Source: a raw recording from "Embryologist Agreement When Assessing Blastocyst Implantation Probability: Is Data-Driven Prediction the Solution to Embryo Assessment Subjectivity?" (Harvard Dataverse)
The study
The deposit holds 143 time-lapse recordings, each of one human IVF embryo. Its spreadsheets show that embryologists and a model graded the videos for implantation probability. There are no treatment or control groups. This embryo's grades and outcome are not given.

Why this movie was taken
It is one of the collection, not chosen for any event, and may be uneventful. One living embryo lies in a round culture microwell of a time-lapse incubator (EmbryoScope-type, inferred). Grey is label-free transmitted light at one focal plane, so parts out of focus may be missed; there is no fluorescent marker. The large bright ring is the wall of the well. 469 frames, about 15.1 min apart, from 0.7 h to 118.3 h on the instrument's clock (frame 100 = 25.5 h, 200 = 50.5 h, 300 = 75.9 h, 400 = 101.0 h). Clock zero is inferred to be insemination. No stimulus is recorded; insemination method, culture conditions and pixel size are unknown. Made from a compressed MP4, shrunk from 500 to 360 px, corner labels blanked, one fixed contrast, no registration. Abrupt whole-field changes of position, focus or brightness are probably instrumental.

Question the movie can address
What does this embryo do over the recorded period, and when does its appearance change?

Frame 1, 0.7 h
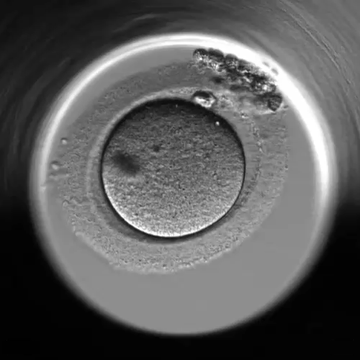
The subject is a human egg at the very start of development, still one large round cell with finely granular cytoplasm. The broad granular outer layer is probably the zona pellucida, the glycoprotein coat that binds sperm and later holds the blastomeres together, perhaps with some cumulus-corona matrix on its outer face. The paler band between this layer and the egg is probably perivitelline space, already present but of uneven width. A clump of remaining cumulus cells lies at the well wall.

In human eggs generally, sperm entry triggers calcium oscillations that release the egg from metaphase II arrest. A second polar body is then extruded, two pronuclei form and fade, and cleavage follows near one day, running initially on maternal stores. The embryonic genome takes over mainly around the 4–8-cell stage, before compaction and blastocyst formation. Without any perturbation, the recording tests whether and when this embryo passes each step.

At 0.7 h no pronuclei or cleavage furrow are visible, which fits an egg at or just after insemination, although fertilization itself cannot be confirmed. The refractile body at the egg's margin lies in the paler band and is probably the first polar body, though an adhering corona cell is possible. The dark, blurred patch in the peripheral cytoplasm may be clustered organelles or something out of focus; it is too diffuse to call a nucleus.

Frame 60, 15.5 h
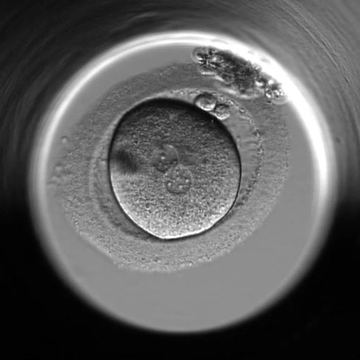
The egg has been activated and is now a zygote with two pronuclei, which strongly supports normal fertilization. The egg surface bulges beside the first small body at about 4 h, a second body is there by 4.2 h, and it rounds up by 13 h. It is probably the second polar body, extruded as meiosis II finished.

Two pronuclei are faintly visible by 10.5 h, and they lie side by side by 13 h. At 15.5 h they are larger, sharply bounded and touching near the cell centre, with small bodies inside that are probably nucleolar precursors. In human zygotes generally, microtubules from the sperm-derived aster and dynein bring the pronuclei together while DNA replicates; neither is visible here. The zygote also narrows slightly and loses its round outline, widening the perivitelline space around it, probably through cortical remodelling.

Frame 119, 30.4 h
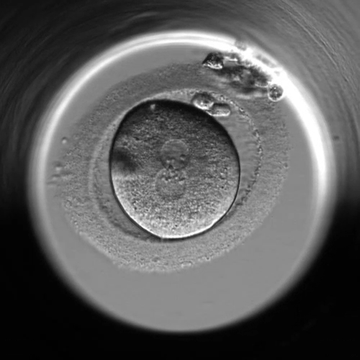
The zygote is preparing both parental genomes for the first mitosis but has not yet entered it. At 15.5 h the nucleolar precursor bodies were scattered through the pronuclei. By 20.6 h they have gathered at the face where the two pronuclei touch, and they stay there through 30.4 h. In human zygotes studied elsewhere, chromatin clusters with these bodies, pulled by dynein along microtubules from centrosomes near that interface, which helps the spindle capture both genomes together. Here only the nucleolar bodies are visible.

The pronuclear pair also turns, mostly by 20.6 h, bringing its axis nearer the polar bodies, and the pronuclei enlarge slightly.

Both pronuclear envelopes remain intact at 30.4 h, with no furrow. Human pronuclei usually fade around 22–27 h, so this zygote is slow if the clock starts at insemination. Delayed replication, a G2 checkpoint or late CDK1 activation could each explain this. The smaller polar body looks elongated at 30.4 h, possibly early degeneration.

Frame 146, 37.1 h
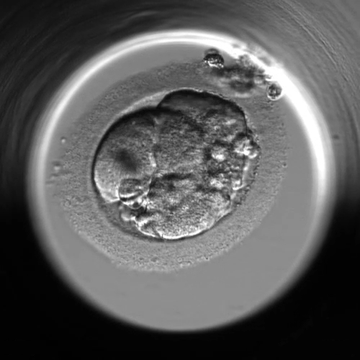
The zygote has entered its first mitosis and cleaved irregularly. One pronucleus is no longer visible at 32.6 h while its partner remains to 33.6 h, suggesting asynchronous envelope breakdown, although loss of focus could contribute. By 33.9 h both have disappeared, presumably as CDK1 activity drove breakdown and spindle assembly. The cortex indents near the polar bodies but stays undivided until about 36.1 h.

At 36.4 h notches on both flanks mark off the portion next to the polar bodies. By 36.6 h that portion ruffles and throws off blebs while the larger one stays smooth and granular, and by 36.9 h a further boundary crosses it. About 3 h thus separate pronuclear loss from partition, within the usual range (2.4 ± 1.7 h to two cells in transferred blastocysts, PMC4074839), so the lateness lies mainly before mitosis.

By 37.1 h at least three large cell-like domains are outlined, with small fragments clustered at two sides. Such rapid partitioning suggests direct cleavage, probably from a multipolar spindle, which in other human embryos often causes chromosome loss (PMC5575028). Normal division with severe blebbing, or transient furrows that later fuse, could look similar. Neither spindle nor nuclei are visible, so the true cell number is uncertain. The dark patch keeps its position despite this rearrangement, making out-of-focus material or an optical effect likelier than clustered organelles.

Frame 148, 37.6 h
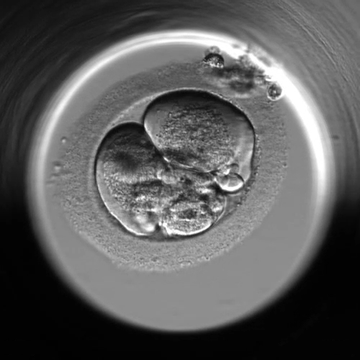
The embryo is completing cytokinesis, and one large blastomere has now clearly separated. At 37.4 h its cleft is deep but it still merges with the cytoplasm below; by 37.6 h a continuous boundary closes it off. Actomyosin constriction and new membrane insertion probably drive this, over tens of minutes. The central domain seen at 37.1 h seems to have been drawn largely into this blastomere, so that earlier partition was partly transient furrowing.

The remaining cytoplasm forms a long blastomere on the opposite side and a smaller cell-like mass, divided by a notch at the margin, with fragments between them. Three unequal products still favour direct cleavage, but the smaller one could be a large anucleate fragment. The blebs have consolidated into fewer, rounder bodies, perhaps by resorption or fusion, or by moving out of focus.

In the large blastomere, organelles gather centrally and leave a clear cortex, probably through microtubule-based transport after mitosis. No nucleus is identifiable yet.

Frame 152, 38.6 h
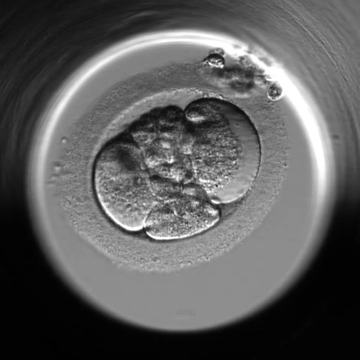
The embryo is still remodelling its cell surfaces, and it is now fragmenting heavily. By 38.1 h the smaller mass has rounded into a sharply bounded body, which it keeps as it broadens, strengthening the case for a third blastomere, though no nucleus confirms it. A curved line across it could be an overlapping membrane.

The large blastomere, by contrast, does not keep the outline I described as closed at 37.6 h, so that separation was not final. It spreads along the side toward the small bodies, and from 38.1 h lobes break up its inner face. At 38.4 h its outer margin buckles, and by 38.6 h a deep notch divides it from a cluster of fragments reaching the embryo surface between the two large cells. Excess cortical contractility after abnormal mitosis probably pinches off cytoplasm, although rotation may also bring existing fragments into view. Its organelles now lie toward the fragments, leaving a wide clear cortex opposite, perhaps through lopsided cortical flow or microtubule transport.

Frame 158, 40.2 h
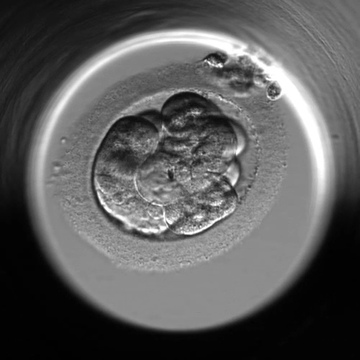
The embryo is still reshaping its surface violently, and the two large blastomeres I described no longer hold together as simple cells. The notch separating one from the fragments flattens by 38.9 h, so it was transient, contrary to my last note's reading of a division. At 39.1 h the long blastomere's outer margin indents, and curved membranes then cross its interior, outlining rounded lobes by 39.9 h. The other keeps its clear cortex until 39.4 h, then within about 15 minutes its edge retracts from the zona and breaks into two organelle-poor blebs. A large lobe later rises beside them.

Bleb speed and clarity suggest cytoplasmic pressure pushing membrane out where the actomyosin cortex has weakened or detached. In human embryos a second cell cycle usually takes around 10–12 h, so this probably continues the abnormal first division rather than starting another mitosis. Rotation could expose some lobes. The smaller mass stays comparatively intact, but without visible nuclei the cell number remains uncertain.

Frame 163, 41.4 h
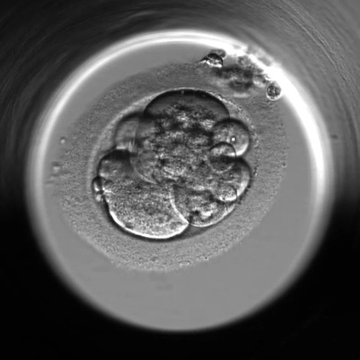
The embryo is shifting from violent blebbing to a slower sorting into rounded cells and persistent fragments. The blastomere nearest the cumulus clump spreads steadily from a small lobe into a broad dome against the zona. Its organelles stay inward, leaving a clear cortical cap, probably through renewed microtubule-based organisation or cortical flow. The end of the long blastomere farthest from the clump becomes smoother and more evenly granular as the small lobes over it disappear, which suggests its cortex is recovering tension. The smaller mass beside it stays lobed.

The marginal blebs do not retract. They round into near-spherical, organelle-poor bodies by 40.9–41.4 h, one holding a refractile droplet, so at least some are probably pinched-off fragments rather than transient blebs. The long blastomere's margin also notches between its smooth end and its upper lobe, which shrinks from the zona, with small fragments in the notch by 41.2 h. A pale body emerges in the space left behind, either as a swelling bleb or as one uncovered by that retreat. No nuclei are identifiable, so I still cannot say which bodies are true blastomeres.

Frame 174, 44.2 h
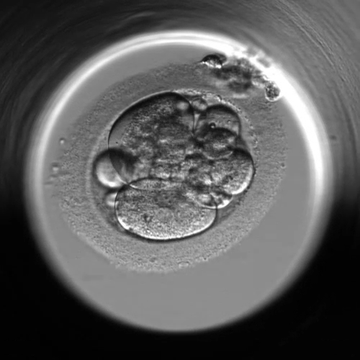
The embryo is settling after its abnormal cleavage, and the two largest cells are regaining smooth, taut surfaces. The long blastomere pulls in its upper lobe by 41.9 h, then slowly rounds into an evenly granular oval with a nearly complete outline by 44.2 h. The cell near the cumulus clump keeps broadening, and its organelles spread toward the surface, thinning the clear cap. Both changes suggest that cortical tension and cytoplasmic organisation are recovering as the cells enter interphase. A faint round outline in the oval cell could be a nucleus, but it is too indistinct to confirm.

The pale body between these cells becomes a smooth, organelle-poor sphere, while the droplet-bearing fragment persists. That supports lasting fragmentation rather than blebs being reabsorbed. Small vesicle-like bodies also appear beside the broad cell from 42.9 h, so some blebbing may continue. The cells and fragments shift around together, suggesting slow rotation inside the zona, which probably explains some of the changing overlaps. No clear new division occurs.

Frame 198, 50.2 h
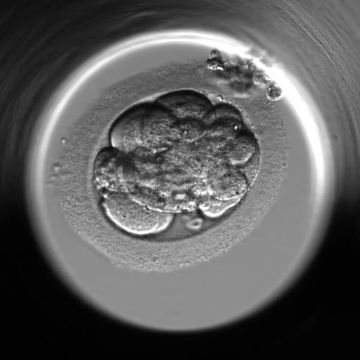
The embryo has gone through a quiet interphase and is now dividing again, about 12 h after its abnormal first cleavage, a fairly typical length for a human second cell cycle. Until 48.2 h the two large cells stay whole. The one near the cumulus clump loses its clear cap, its organelles disperse evenly and its outline becomes round and taut, probably mitotic rounding after cortical actomyosin stiffens.

By 49.2 h new boundaries cross that cell, and one portion again has central organelles and a clear cortex, as after the first division. The oval cell follows. Still whole and rounder at 49.2 h, it leaves only a smaller dome by 50.2 h, with lobes and vesicles over the embryo's centre. Staggered divisions suggest that both are nucleated blastomeres on independent cell-cycle clocks, although blebbing and rotation could mimic partition. The smaller mass shows no clear division, so it may be lagging or anucleate. Fresh vesicles suggest renewed fragmentation, and the number of daughter cells cannot be counted.

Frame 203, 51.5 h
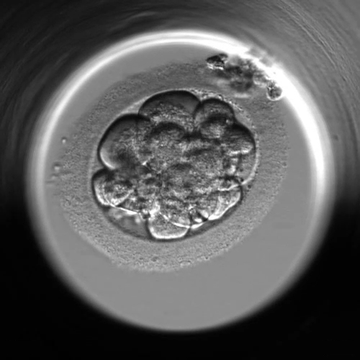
The embryo is finishing this round of cleavage, with some surfaces settling into rounded cells while others still bleb and retract. Next to the cumulus clump, clefts deepen between neighbouring domes. The two largest draw their organelles inward and keep wide clear caps, the same cortex-organelle separation that followed the first division. That fits daughter cells leaving mitosis, probably through microtubule-based transport, though no nuclei confirm it.

On the opposite side, the granular dome left by the oval cell swells slightly by 50.5 h and spreads flat along the zona at 51.0 h. Within about 15 minutes it withdraws, leaving a small, clearer lobe and empty perivitelline space with vesicles. It was therefore not yet the settled remnant I implied; cortical contraction probably drew its cytoplasm back toward the crowded centre, where new rounded outlines emerge by 51.5 h.

Neighbouring domes shift together around the zona, so slow rotation contributes, but it does not easily explain such abrupt shrinkage. Overlap and fragments still prevent a reliable cell count.

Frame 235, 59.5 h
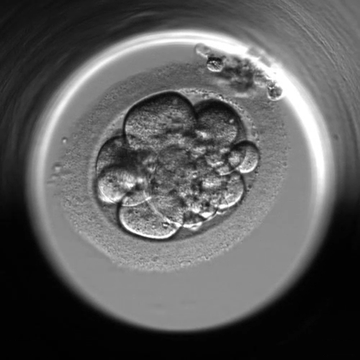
The embryo has mostly returned to interphase after its second, irregular round of cleavage. By 52.7 h the blebbing domes have become fewer, smoother and broader, and the cytoplasm that withdrew from the side opposite the cumulus clump has spread back into a large granular dome, so that retreat was temporary. In the dome nearest the clump, organelles have dispersed through the clear cap by 54.2 h. This repeats the recovery after first cleavage, probably as cortical tension and microtubule organisation normalise.

One neighbouring cell lags, keeping its clear cortex until 55.5 h. Over the next hour or so organelles fill that cortex while the cell keeps its outer outline, so it is recovering rather than dividing. From 56 h it and a smaller rounded neighbour, already present beside it, overlap more and more, and that neighbour is sharply outlined by 59.5 h. No furrow crosses either cell and the change is gradual, which fits cells sliding or turning within the zona.

Small fragments persist among the cells on the side away from it. Clefts remain deep, so compaction has not begun, and without visible nuclei the blastomere count remains uncertain.

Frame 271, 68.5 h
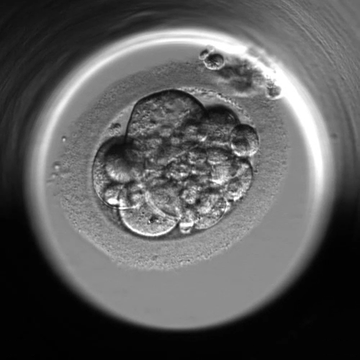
The embryo stays quiet for several hours, then begins a third, staggered round of surface remodelling that is probably cleavage. Until 64.0 h the large cell nearest the cumulus clump and its main neighbours keep smooth, evenly granular outlines, consistent with interphase. By 61.0 h the sharply outlined body of 59.5 h has given way to a broader dome, as expected if overlapping cells are still shifting.

Change begins on the side away from the clump. Abruptly at 65.5 h a new lobe pushes toward the zona; it is a rounded dome by 66–67 h, and smaller bodies crowd around it by 68.5 h. The large cell near the clump follows. It draws away from its neighbours into a nearly complete sphere by 67.0–68.3 h, probably mitotic rounding as cortical actomyosin stiffens, and by 68.5 h it is narrower, angular and coarsely mottled. The same cell-sized narrowing preceded partition at 48.9 h, which favours division, though renewed fragmentation without mitosis still fits.

That puts about 15–18 h between rounds, at the longer end of, but within, the usual third cell cycle in other human embryos (14.4 ± 5.4 h, PMC4074839). Clefts remain deep, with no compaction.

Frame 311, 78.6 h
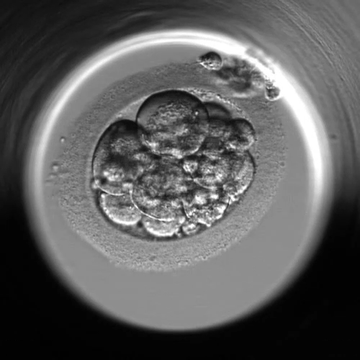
The embryo completes its third burst of surface remodelling quickly, then its larger cells settle without starting to compact. Between 68.5 and 70.3 h the mottled cell nearest the cumulus clump becomes a smooth dome with inward-gathered organelles and a clear cortex, while new outlines appear at its flank and on the opposite side. As this repeats the pattern after both earlier rounds, and several of these profiles persist to 78.6 h, cleavage now looks likelier than fragmentation alone, though the true cell number stays uncertain.

From 73.6 h the dome rounds slowly into a nearly complete sphere. A paler zone among its organelles at 71.8–75.3 h could be a nucleus. Its clear cortex lasts at least 8 h, longer than after the second round, perhaps because organelle redistribution or cell-cycle progress is delayed. In human embryos generally, E-cadherin adhesion and actomyosin begin flattening contacts around 80–90 h; here cells remain rounded with deep clefts and persistent fragments, so compaction is not yet visible.

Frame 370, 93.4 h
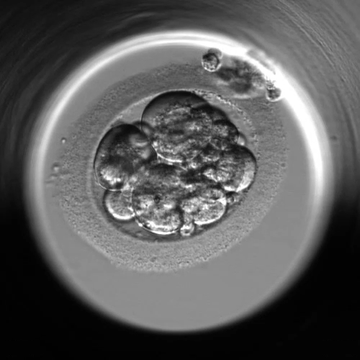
The embryo briefly approaches a smoother, fuller arrangement, then goes through another burst of remodelling and ends without compacting. Up to 83.6 h the dome nearest the cumulus clump broadens while its organelles spread through the clear cortex, as after earlier rounds. Some boundaries become harder to follow, but the outer clefts remain, so this is at most weak adhesion and probably mostly cytoplasmic recovery.

By 86.1 h the dome has regained a clear cap. A pale round zone ringed by organelles lies in it until about 87.9 h and could be a nucleus, but it ends up wider than the earlier pronuclei, so an overlapping cell is possible. A central cell looks stretched across the embryo at 88.4 h; within 15 minutes it is gone and several rounded profiles occupy its place, while most movement is confined to about 87–90 h. That abruptness resembles the earlier partitions and favours a fourth, staggered round of cleavage, although movement or overlap of cells fits too.

By 93.4 h the cells are rounder, with more open space beside the zona. Human embryos are often compacting by now; persistent cortical tension, weak E-cadherin adhesion or chromosome errors could each explain this delay.

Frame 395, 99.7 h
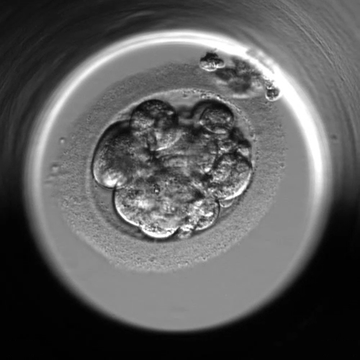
The embryo is remodelling again: the dome nearest the cumulus clump breaks up abruptly, probably in another delayed cleavage. Its organelles spread through the clear cap between 93.4 and 97.7 h. By 98.7 h it is a tall, sharply bounded oval reaching deep into the embryo, with a paler centre. An hour later only a smaller rounded lobe remains there, beside newly open perivitelline space and a broad central profile crossed by faint curved boundaries. Elongation then partition fits cytokinesis, about 12 h after the cap returned, though contraction or blebbing remains possible. The rounded body on the other side of the gap already existed at 98.7 h, so it is probably a displaced neighbour, not a daughter.

On the side away from the clump, a pale cell swells by 96.7 h, then blends with its neighbours into a broader mass with indistinct internal borders by 99.7 h. This could be local adhesion, the first hint of partial compaction, or simply overlap. Deep clefts elsewhere rule out whole-embryo compaction.

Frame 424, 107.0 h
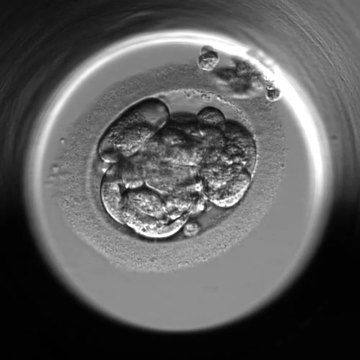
The embryo is now probably compacting, but only partly and late. On the side nearest the cumulus clump, separate domes at 99.7 h merge by 103.2 h into one coarsely granular mass with a smooth outer edge, which persists to 107.0 h. This strengthens the earlier hint of partial compaction, though that hint came from the opposite side. E-cadherin contacts and cortical actomyosin probably drive it.

A dome fills the new gap by 101.0 h, then flattens inward, so that gap was temporary. Beside it, a cell elongates and keeps a clear cap from 102.2 h, perhaps after dividing. A rounded body near the clump and a small refractile one opposite stay outside the mass; in other human embryos, partial compaction often excludes cells or fragments, sometimes abnormal ones.

On the side away from the clump, a notch at 105.7 h becomes an angular, sharply edged cleft around a granular body by 107.0 h. Early fluid accumulation is possible, but cell retraction or division fits equally well; no blastocoel is established.

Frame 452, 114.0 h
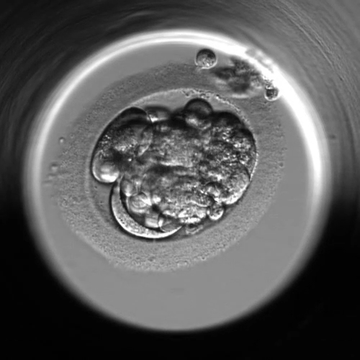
The embryo remains partly compacted, and on the side away from the cumulus clump small clear spaces repeatedly open beneath its outer cells and then shut, probably the first attempts at cavitation. The angular cleft is widest at 107.3 h, shrinks by 107.5 h and is gone by 107.8 h. A second gap appears by about 109.3 h, and at 109.8 h it curves beneath a crescent-shaped outer cell with rounded bodies inside; 15 minutes later it has closed. The site is then a smooth dome at 110.5–111.8 h, and its flank draws back from the zona. By 112.8–113.0 h a third gap opens, and at 114.0 h it again separates a thin crescent from rounded, vesicle-like bodies.

In cavitating embryos generally, tight junctions seal the outer cells while ion pumping draws in water. Gradual opening and abrupt closing at one site fits fluid held by an imperfect seal, with the crescent perhaps an early trophectoderm-like cell. Inner cells pulling away or an outer cell wrapping around fragments fits too. Without lasting expansion or zona thinning, no blastocoel is established.

The coarsely granular mass nearest the cumulus clump persists, while small vesicles fill the notch beside it by 111.8 h, suggesting continued fragmentation. The elongated cell's clear cap shrinks as a clear swelling enlarges at its other end, probably through cortical redistribution or blebbing.

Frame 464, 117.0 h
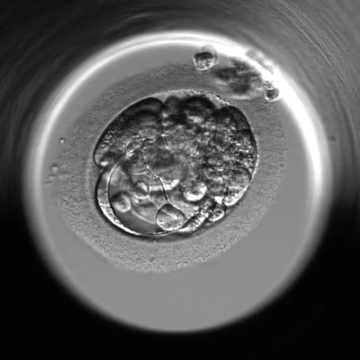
The embryo is now probably forming a blastocoel, with fluid pushing its outer layer toward the zona. The gap beneath the crescent-shaped cell widens steadily from 114.5 h rather than appearing at once, and by 117.0 h it is a broad clear cavity spanning much of the side away from the cumulus clump. The crescent thins and spreads as perivitelline space there is lost. This favours fluid over the retraction or wrapping I left open at 114.0 h, and implies that at least some outer cells seal well enough to hold pressure, probably through tight junctions and Na⁺/K⁺-ATPase-driven water entry. A giant vacuole remains possible.

Fine boundaries meeting at a point from 115.5 h and stretching by 117.0 h could be thin trophectoderm-like cell borders or cytoplasmic strands. Rounded bodies in or over the cavity are probably excluded cells or fragments. The elongated cell's clear swelling shrinks as the cavity grows against it. The granular mass persists, but no inner cell mass can be identified, and the zona has not clearly thinned.

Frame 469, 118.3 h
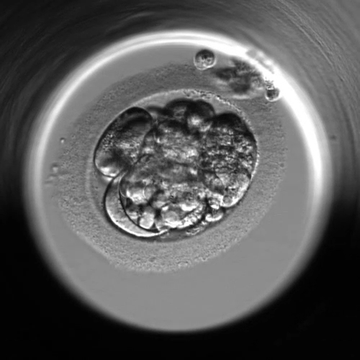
The embryo's new cavity collapses within a single 15-minute interval, and the recording ends before it clearly reforms. Between 117.0 and 117.3 h the clear space disappears, granular cells and vesicle-like bodies fill its place, and perivitelline space reopens around the embryo. The stretched crescent recoils into a thicker cell, so it had probably been held thin by fluid pressure. This is the third and largest closure at this site, after those at about 107.5 and 110.0 h. Repetition favours a blastocoel with a leaky or weak wall over a single giant vacuole rupturing, though vacuoles are not excluded. A junction or outer cell probably gave way, perhaps under cortical contraction or during a division, and fluid escaped faster than ion pumping could replace it. In other human blastocysts spontaneous collapse is common, about 37% in pooled studies, and its mechanism is unsettled (PMC10546075).

Afterward the outlines of neighbouring cells sharpen, suggesting weak or incomplete compaction. A faint oval inside the crescent at 118.0 h could be its nucleus. By 118.3 h the crescent thins again and a narrow gap lies beneath it, a possible start of refilling. At the end the embryo is fragmented and only partly compacted, without an expanded blastocoel or identifiable inner cell mass; its viability cannot be judged here.

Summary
A human zygote divides on stored maternal products, then must activate its own genome, compact and pump fluid to make a blastocyst. This embryo passed the first steps but became disordered at first cleavage. Probable second polar body extrusion at about 4 h and two pronuclei by 10.5 h strongly support normal fertilization. The pronuclei persisted late, disappearing at 32.6–33.9 h. Partition from 36.4 h gave at least three unequal cell-like domains by 37.1 h, followed by hours of blebbing and lasting fragmentation, probably from abnormal mitosis with excess cortical contractility.

Further bursts of remodelling, probably staggered cleavages, came around 48–52, 65–70, 87–90 and 98–101 h, separated by calmer periods when cells smoothed and organelles dispersed. Partial compaction probably began between 99.7 and 103.2 h. Clear spaces then opened three times on the side away from the cumulus clump: about 105.7–107.3 h, 109.3–109.8 h and 112.8–117.0 h. Each closed quickly. The last was by far the largest, probably a blastocoel, and collapsed by 117.3 h. At 118.3 h the embryo was partly compacted and fragmented, with a narrow gap beneath one crescent-shaped cell.

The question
The movie answers this partly. It clearly dates the large changes: paired pronuclei at 10.5–15.5 h, their loss by 33.9 h, irregular partition at 36.4–37.1 h, heavy fragmentation at 38.1–40.2 h, and repeated appearance and loss of clear spaces at 105.7–117.3 h. The frames at 0.7, 38.6, 51.5, 93.4 and 118.3 h show the course from single egg to fragmented, multicellular-looking embryo that still has deep clefts at 93.4 h.

It does not show how many nucleated cells arose, because nuclei are rarely discernible and one focal plane hides overlaps. Later cleavages, compaction and the blastocoel are therefore probable. Cause, chromosome content and implantation potential remain unanswered.

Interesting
First, large cells repeatedly gathered their organelles inward, leaving a clear cortex after remodelling, then dispersed them. This could mark mitotic exit and microtubule reassembly. I am confident of the pattern, less of its meaning, since a cap also reappeared by 86.1 h before obvious division. Live tubulin, mitochondrial and DNA imaging in donated embryos could test it.

Second, pronuclear loss looked asynchronous from 32.6 to 33.6 h, and cleavage into at least three domains followed. Unequal replication or a multipolar spindle could link them, but focus loss and blebbing keep my confidence low to moderate. Multi-plane DNA and spindle imaging, then single-cell sequencing in comparable donated embryos, would test this.

Third, clear spaces at one site opened gradually and shut within about 15–30 minutes, three times, and at the last closure the stretched crescent thickened. I am confident of the repeated closures, moderately of fluid leaking through an imperfect seal; retracting cells or ruptured vacuoles are possible. Faster three-dimensional imaging with an extracellular dye and junction labels could separate leakage, contraction and vacuole rupture.

